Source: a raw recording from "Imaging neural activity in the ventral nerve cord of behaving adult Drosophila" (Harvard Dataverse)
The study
The authors open the dorsal thorax of adult Drosophila to image the nerve cord or neck connective by two-photon microscopy while the tethered fly moves on a ball.

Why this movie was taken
One of many trials collected to assess the functional properties of Moonwalker Ascending Neurons (MAN > GCaMP6s; tdTomato), which project from nerve cord to brain. Left: x-z cross-section of the neck connective. A dorsal and a ventral pair are labelled, but spots are not individually identified and may include other axons. Cyan, GCaMP6s (calcium); red, tdTomato (activity-independent); white, both. Cyan rising relative to red reports calcium; shared changes or shifts suggest tissue motion, which is not corrected. Horizontal 0.104 µm/px; depth scale unknown; fly's left/right unrecorded. Each image averages 2 scans, smoothed, with fixed contrast per channel. Right: simultaneous infrared side view, one snapshot per frame, so steps and walking direction are not resolved; computed yellow tint marks pixels that moved during that frame. 300 frames, 0.821 s apart, 0-245.4 s. Behaviour is spontaneous except for an air puff at 126.5 s. No control group.

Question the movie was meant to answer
Does calcium in these axons change over the trial, and is any change related to the fly's movements?

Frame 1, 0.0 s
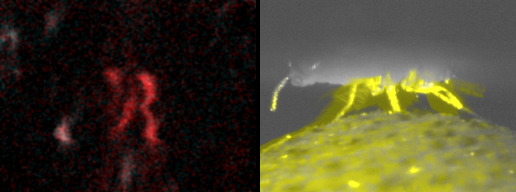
The Moonwalker Ascending Neurons carry signals from the ventral nerve cord, where leg motor circuits lie, through the neck connective to the brain. In other work, activating moonwalker neurons drove backward walking, with the ascending cells contributing, so they may link leg control to the brain's choice of action. When such an axon fires, voltage-gated channels admit calcium and GCaMP6s brightens, then decays over a second or more. tdTomato in the same axons ignores calcium and shows whether they are present and in focus. The trial asks whether calcium rises with spontaneous movement, and whether it does after the later air puff.

The fly is already active, with the legs and much of the ball surface marked as moving, which suggests walking, although a single snapshot cannot give its direction. Despite this, the central axon profiles are dominated by tdTomato with barely any GCaMP signal, so calcium in them appears low and leg movement alone is not visibly driving them. They probably include the dorsal and ventral pairs, but their wavy outlines may be distorted by tissue motion during the scan. The paler peripheral spots carry both signals, and could be other axons with higher resting calcium or autofluorescent tissue.

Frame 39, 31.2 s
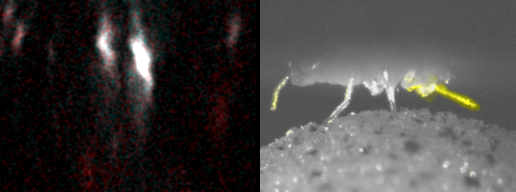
Calcium rises in both central axons while the fly walks, drains while it stands and returns when it walks again. GCaMP jumps between 2.5 and 3.3 s, as the ball briefly halts within a walking bout, and stays high through 5.7 s. The fly then stands until about 10 s, first waving and then planting an end leg, and the GCaMP share falls steadily to a low at 10.7 s, so spiking probably stops and pumps clear the calcium. Walking restarts at 10.7-11.5 s and calcium is already much higher at 11.5 s, probably because shared input fires both axons in bursts.

Calcium then stays high to 28.7 s through walking broken by pauses of a second or two. It is still high at 15.6 s over a nearly still ball, which the slow decay of indicator and calcium can explain. The neighbouring profile stays tdTomato-rich at 20.5 and 26.3 s, so focus or tissue motion alone cannot explain the rise.

The fly has now stood since 29.5 s, moving only an end leg. The brightest axon saturates because tdTomato has brightened too; relative to it, GCaMP has already begun to fall.

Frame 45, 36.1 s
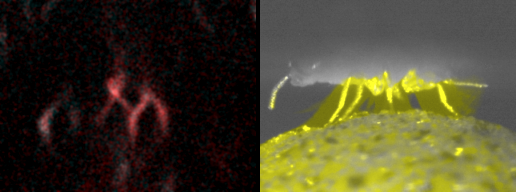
Calcium drains from both central axons because the fly has stopped walking, and the next walking bout does not reload it. The fly has stood since 29.5 s; GCaMP drops below tdTomato by 32.0 s, is about half of it at 32.8 s and is low by 34.5 s, while the upper peripheral profiles keep both signals, so focus loss alone is not the cause. The smooth fall, with a time constant of about 2.5 s, fits spiking that has slowed or stopped while pumps and buffers clear calcium and the indicator unbinds it.

The active end leg is lowered and planted as calcium falls, and legs and ball are then still until walking begins at 34.5 s. That walking is vigorous at 35.3-36.1 s, yet GCaMP stays low, which argues against these axons signalling walking in general. In other recordings, MAN activity was associated mainly with pushing the ball and walking backward, and more weakly with forward walking [PMC10076225], so this may be a bout of a type that barely recruits them. An end leg is held out again at 36.1 s without calcium, so extension alone is insufficient.

The forked axon shapes during walking are probably tissue-motion distortion, not branching.

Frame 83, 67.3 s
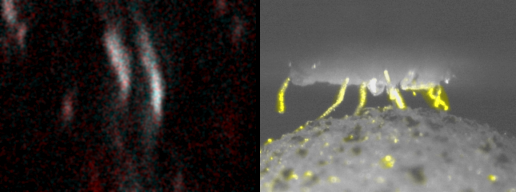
Calcium surges in both central axons within about two seconds of the fly starting to walk, holds while it walks, then slowly subsides. The fly stands from 38.6 to 44.3 s and the axons drain to their lowest level so far. As legs and ball start moving at 45.1 s the GCaMP share begins to climb, GCaMP overtakes tdTomato by 46.0 s and the signal peaks near 49 s, still strong at 51.7 s. The neighbouring peripheral profile stays tdTomato-rich, so tissue motion cannot explain the rise. This bout therefore recruits the axons, unlike the equally vigorous one just after 34.5 s, probably because input from the leg circuits or the fly's state differs between them.

The GCaMP share then falls through 56.6 and 62.4 s to an intermediate level at 67.3 s. This is slow for clearance alone, and the fly is mostly walking, so spiking probably tapers while movement continues.

The fly waves an extended end leg over a still ball at 41.0 s without calcium, weakening the earlier link to end-leg movement. At 67.3 s the ball pauses for a moment and the legs at that end move close together, possibly grooming.

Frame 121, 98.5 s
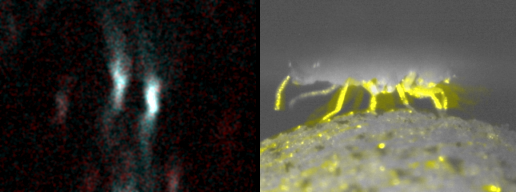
Calcium in both central axons rises and falls several times, following the fly's stops and starts. With the fly briefly standing it falls to a low at 73.9 s, then climbs past tdTomato by 78.0 s once legs and ball move. Short pauses around 80-81, 84, 87 and 93-94 s each bring a dip, and renewed movement brings calcium back, most strongly at 96.9-98.5 s. Both axons follow this sequence, so shared input probably drives bursts of spikes during movement, with calcium clearing between them.

The fly moves vigorously at 78.0 and 98.5 s with high calcium, while at 72.2 s it works an end leg over a still ball and calcium drains. The lower calcium at 87.8 s comes at the end of a pause. At 93.6 s the ball is still while calcium remains raised, but it is falling from the 90-93 s peak, so this is residue of the preceding bout rather than a rise without walking.

The axons shift within the connective during movement. However, the neighbouring profile stays tdTomato-rich, so displacement alone is unlikely to explain the rises.

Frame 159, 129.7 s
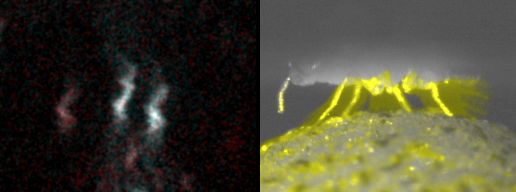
Calcium in both central axons falls in steps to a very low level, then surges within about 1.5 s of the air puff. The fall is not one slow decay. The GCaMP share drops to a low by 105-106 s around a brief stop, partly recovers by 107.5-108.3 s as the fly walks, and settles lower through 109.2 and 114.1 s. It stays low during vigorous walking at 115-117 s, and only after the fly stands still from 118.2 s does it drain to its floor by 120-125 s. Weak, renewed spiking during walking probably delayed full clearance.

The lowest calcium comes while the fly stands, working its legs close together at one end, probably grooming, which weakens the idea that grooming drives these axons. The fly starts moving at about the time of the puff; GCaMP is still low at 127.2 s, much higher by 128.0 s and strong now in both axons, while the neighbouring profile remains tdTomato-rich. The puff may have excited them through sensory pathways or through the movement it evoked; one trial with similar spontaneous rises cannot separate these.

Movement alone is insufficient: the ball moves at least as strongly at 115-117 s, yet GCaMP is much weaker. Walking direction or another action may matter.

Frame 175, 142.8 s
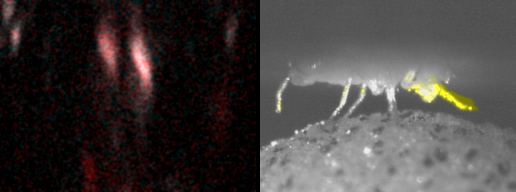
Calcium in both central axons climbs further after the puff, stays high for several seconds, then begins to clear once vigorous walking ends. GCaMP dominates tdTomato at 132.1, 136.2 and 138.7 s, while the fly works its legs and the ball turns. At 138.7 s, 12 s after the puff, a single initial burst would probably have faded, so repeated spiking probably sustains the signal, whether driven by movement or lingering arousal.

At 133.0-133.8 s the ball is nearly still; GCaMP dips slightly but remains bright, carried over from recent spikes, and recovers when walking resumes. The fly stops at about 140.3 s, when GCaMP still slightly exceeds tdTomato. The share then falls in every frame, and by 142.8 s GCaMP has dropped to about half its level relative to tdTomato, so the axons remain in view and are losing calcium, but have not finished clearing it. The fall follows the end of walking, as expected if spikes stop and pumps and indicator unbinding set its pace.

The fly now waves an end leg over a still ball while calcium falls, which further weakens a link to that action.

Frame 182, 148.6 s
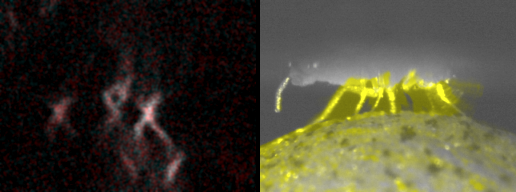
The central axons finish clearing calcium while the fly stands, then probably begin to reload just after it starts moving vigorously. GCaMP still contributes to both at 142.8 s, most clearly in the brighter one, but tdTomato almost alone remains by 146.1 and 146.9 s, about 6 s after the fly stopped walking. The smooth decline has a time constant of about 2 s, much like earlier standing pauses, so it needs no continued spiking.

The waving end leg is planted by 144.4 s, and the ball stays still until legs and ball move together at 147.7 s. The axons are then still tdTomato-rich, but by 148.6 s GCaMP nearly matches tdTomato in the central profiles, while a displaced neighbour stays redder. Spiking may follow movement onset, or begin with it and be delayed by the indicator. Unlike the walking at 34.5–36.1 s, this bout appears to recruit them quickly.

The looped and crossed outlines are motion distortion, making axon identity and the size of the rise uncertain.

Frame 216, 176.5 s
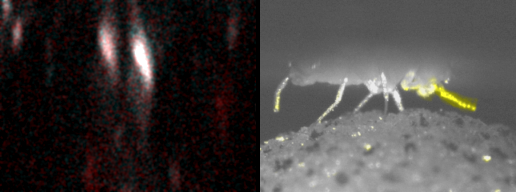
Calcium in both central axons falls, stays low through about 9 s of vigorous walking, then switches on abruptly, showing that vigorous walking alone does not recruit them. GCaMP nearly matches tdTomato at 153.5 s as the fly stands, then fades; it stays low at 157.6 and 162.5 s although legs and ball move hard from 156.0 s. Between 165.0 and 165.8 s it jumps, just as the ball slows to a brief halt, and it dominates both axons at 167.4 s while the neighbouring profile stays tdTomato-rich. The axons lie similarly at 157.6 and 167.4 s, so displacement is a poor explanation. Shared input probably switched on a burst of spikes. A jump at a momentary halt would fit a change of walking direction or a shift to another action, but these snapshots cannot tell.

The signal dips towards balance at 171.5 s and rises again to a second peak by 173-175 s as legs and ball move. The fly now stands, waving an end leg over a still ball. GCaMP persists from that second peak but its share is already falling; tdTomato has brightened too and one axon saturates, so the extra brightness is not a new calcium rise.

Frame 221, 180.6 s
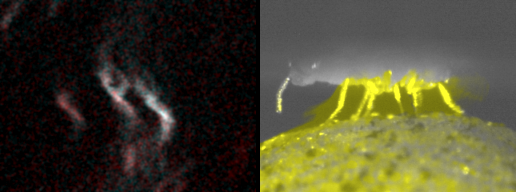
Both central axons clear calcium while the fly stands, then reload within about a second of vigorous movement starting. GCaMP fades relative to tdTomato at 177.3 and 178.1 s and is low at 178.9 s, consistent with spiking stopping and the indicator unbinding. Part of the first drop is shared dimming, probably a focus shift. The ratio falls with a time constant of about 2.3 s, close to that after the walking bout that ended at 140 s, so similar clearance probably sets the pace whenever the axons fall silent.

The fly lowers its waving end leg and works the legs there close together until legs and ball move strongly at 178.9 s. At 179.7 s, tdTomato-rich profiles appear beside displaced, GCaMP-rich ones, probably successive scans straddling the rise. By 180.6 s GCaMP nearly matches tdTomato in both axons, while a neighbour stays redder. This resembles the 147.7 s onset, so starting some movement bouts probably recruits them, although the walking at 34.5 s did not.

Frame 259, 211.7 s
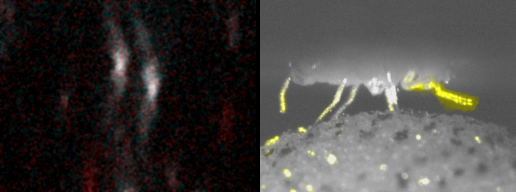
Calcium in both central axons drains when the fly stands, stays low through one walking bout and reloads in the next. GCaMP nearly matches tdTomato during vigorous walking at 185.5 s. The fly stands from 188.8 s and GCaMP fades through 191.2 s. It then walks vigorously at 193-195 s, but GCaMP recovers only slightly, is low again when the fly stands at 196.2 s, and reaches its lowest level near 199 s. The following bout starts at 199.5 s, and this time the axons respond: at 201.1 s tdTomato-rich profiles lie beside displaced, GCaMP-richer ones, probably two scans straddling the rise, though separate axons remain possible. GCaMP matches tdTomato by 206.8 s, while a neighbour stays redder, and peaks near 209-210 s.

The fly now stands over an almost still ball, yet both axons remain loaded with calcium. They lie much as at 191.2 s, when GCaMP was far weaker, which is strong evidence that the difference is calcium rather than tissue position. An end leg is waving, but similar end-leg activity at 196.2 s came without calcium, so the signal is probably left from the bout just ended. Two bouts within 10 s thus recruit the axons differently, so something about the action, not walking itself, probably decides.

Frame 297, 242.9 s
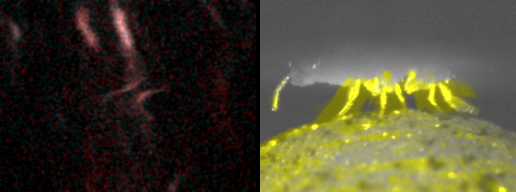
Calcium in both central axons stays low to intermediate as the fly alternates short walks and stops, then rises for about 6 s and drops again. It falls as the fly stands at 212-213 s, recovers briefly near 216 s and falls again during a stop at 217-218 s. Vigorous walking at 219-222 s hardly raises it, and by 222.4 s tdTomato is dominant. Small recoveries around 227-229 s and a dip with the next stop follow. At 234.7 s, as the fly walks again, GCaMP climbs, and it stays near tdTomato from 235 to 240.5 s before losing ground with a stop at 241-242 s. At 232.3 s the peripheral profile is richer in GCaMP than the central axons, so the low signal is in the central axons themselves.

The ball moves strongly at both 222.4 and 238.0 s, yet only the later moment shows high calcium, so movement vigour cannot set it. The fly's action or direction of walking may differ between bouts, or recruitment may need the right state. The 238.0 s profiles are badly distorted by motion, but the rise spans several frames and the neighbour stays redder, so it is probably real.

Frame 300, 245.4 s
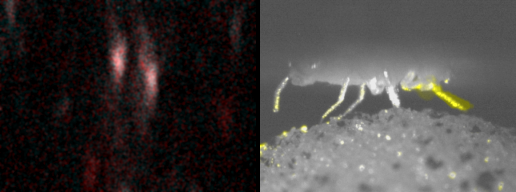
Both central axons end the trial with intermediate calcium as the fly stops walking. tdTomato still leads at 243.8 s as the ball slows. At 244.6 s, with the ball nearly still, GCaMP comes closer to tdTomato in both axons, but tdTomato leads again now. The axons hold their position across these last two moments, so displacement is unlikely to explain that drop. A few late spikes could have caused the brief recovery, but a single sample taken just as the tissue settles cannot establish a burst. The fly now mainly moves one end leg without strong calcium, again arguing against a link to that action.

Over the whole trial, calcium in these axons clearly changes, repeatedly and in both together. It climbs during or just after the start of movement and falls whenever the fly stands for more than a second or two, at a similar pace each time. Yet some vigorous walking bouts bring almost no rise. Shared input probably reports a particular action, walking direction or state rather than movement vigour. Resolved steps and repeated puffs would be needed to tell which.

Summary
Moonwalker Ascending Neurons carry nerve-cord signals to the brain. When their axons spike, calcium enters and GCaMP6s brightens relative to tdTomato; pumps then clear the calcium. Here, two central axon profiles repeatedly loaded and cleared calcium together, probably through shared input. Calcium was low during walking at 0.0–2.5 s, jumped at 3.3 s, drained by 10.7 s as the fly stood, and was high during and just after walking from 12 to 31 s. It drained again by 34 s and stayed low as walking resumed at 34.5–37 s. It surged as walking restarted at 45 s, then declined slowly, and dipped with each short stop from 70 to 98 s. It fell in steps, with a partial rebound near 108 s, to its floor at 120–126 s. Within about 1.5 s of the 126.5 s puff it rose again, and it cleared by about 146 s once the fly stood. Later rises began at 148.6, 165.8, 179.7, 201 and 234.7 s, and the trial ended at an intermediate level. Calcium did not climb while the ball stayed still; the signal seen during end-leg waving was left from preceding movement and falling.

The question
The movie answers the question partly. Calcium clearly changes: at 191.2 and 211.7 s the axons lie similarly, but GCaMP is weak at the first and strong at the second, and neighbours stay tdTomato-rich during several rises. It is related to movement. Across 68 steps between frames with the ball still in both, calcium fell in 67 and never rose appreciably, whereas most movement bouts after standing raised it within about 2 s. Movement is not sufficient, however: calcium stayed low through vigorous walking at 34.5–37, 115–117, 156–165, 193–195 and 220–222 s, and low-calcium walking moved the ball slightly more, not less, than high-calcium walking. High calcium follows the puff, but the puff also started movement, and one puff among similar spontaneous rises cannot establish a sensory response. Unresolved steps and uncorrected motion limit this further.

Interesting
1. Some movement bouts recruit the axons within one to two seconds (45.1, 147.7, 178.9 s), but others never do (34.5, 114.9, 156.0, 192.9 s). Twice, at 3.3 and 165.8 s, calcium switched on abruptly within ongoing walking as the ball briefly halted. They could report direction, a particular action or arousal; in other recordings MAN activity was associated with pushing the ball and backward walking more than forward walking [PMC10076225]. I am fairly confident of the difference, not its meaning. Faster video with ball tracking, aligned to many onsets, would test it.

2. The two central profiles rise and fall almost identically (correlation 0.99 at this sampling), while neighbours often differ, suggesting common input or coupling. I am fairly confident of the slow synchrony, but the axons' identity is uncertain and blurred light may inflate it. Faster imaging of individually labelled axons, then silencing candidate inputs or gap junctions, could test this.

3. Calcium clears at nearly the same pace in most standing pauses, with a time constant of about 2–2.5 s. The long decline before 124.8 s is not slower clearance: the fly kept walking for most of it, with weak renewed calcium, and full clearance came once it stood. So clearance is probably a fixed property of the axon and indicator, and the duration of spiking varies. I am fairly confident of the pace, given sampling every 0.8 s. Paired electrophysiology and imaging would separate spiking from calcium clearance.

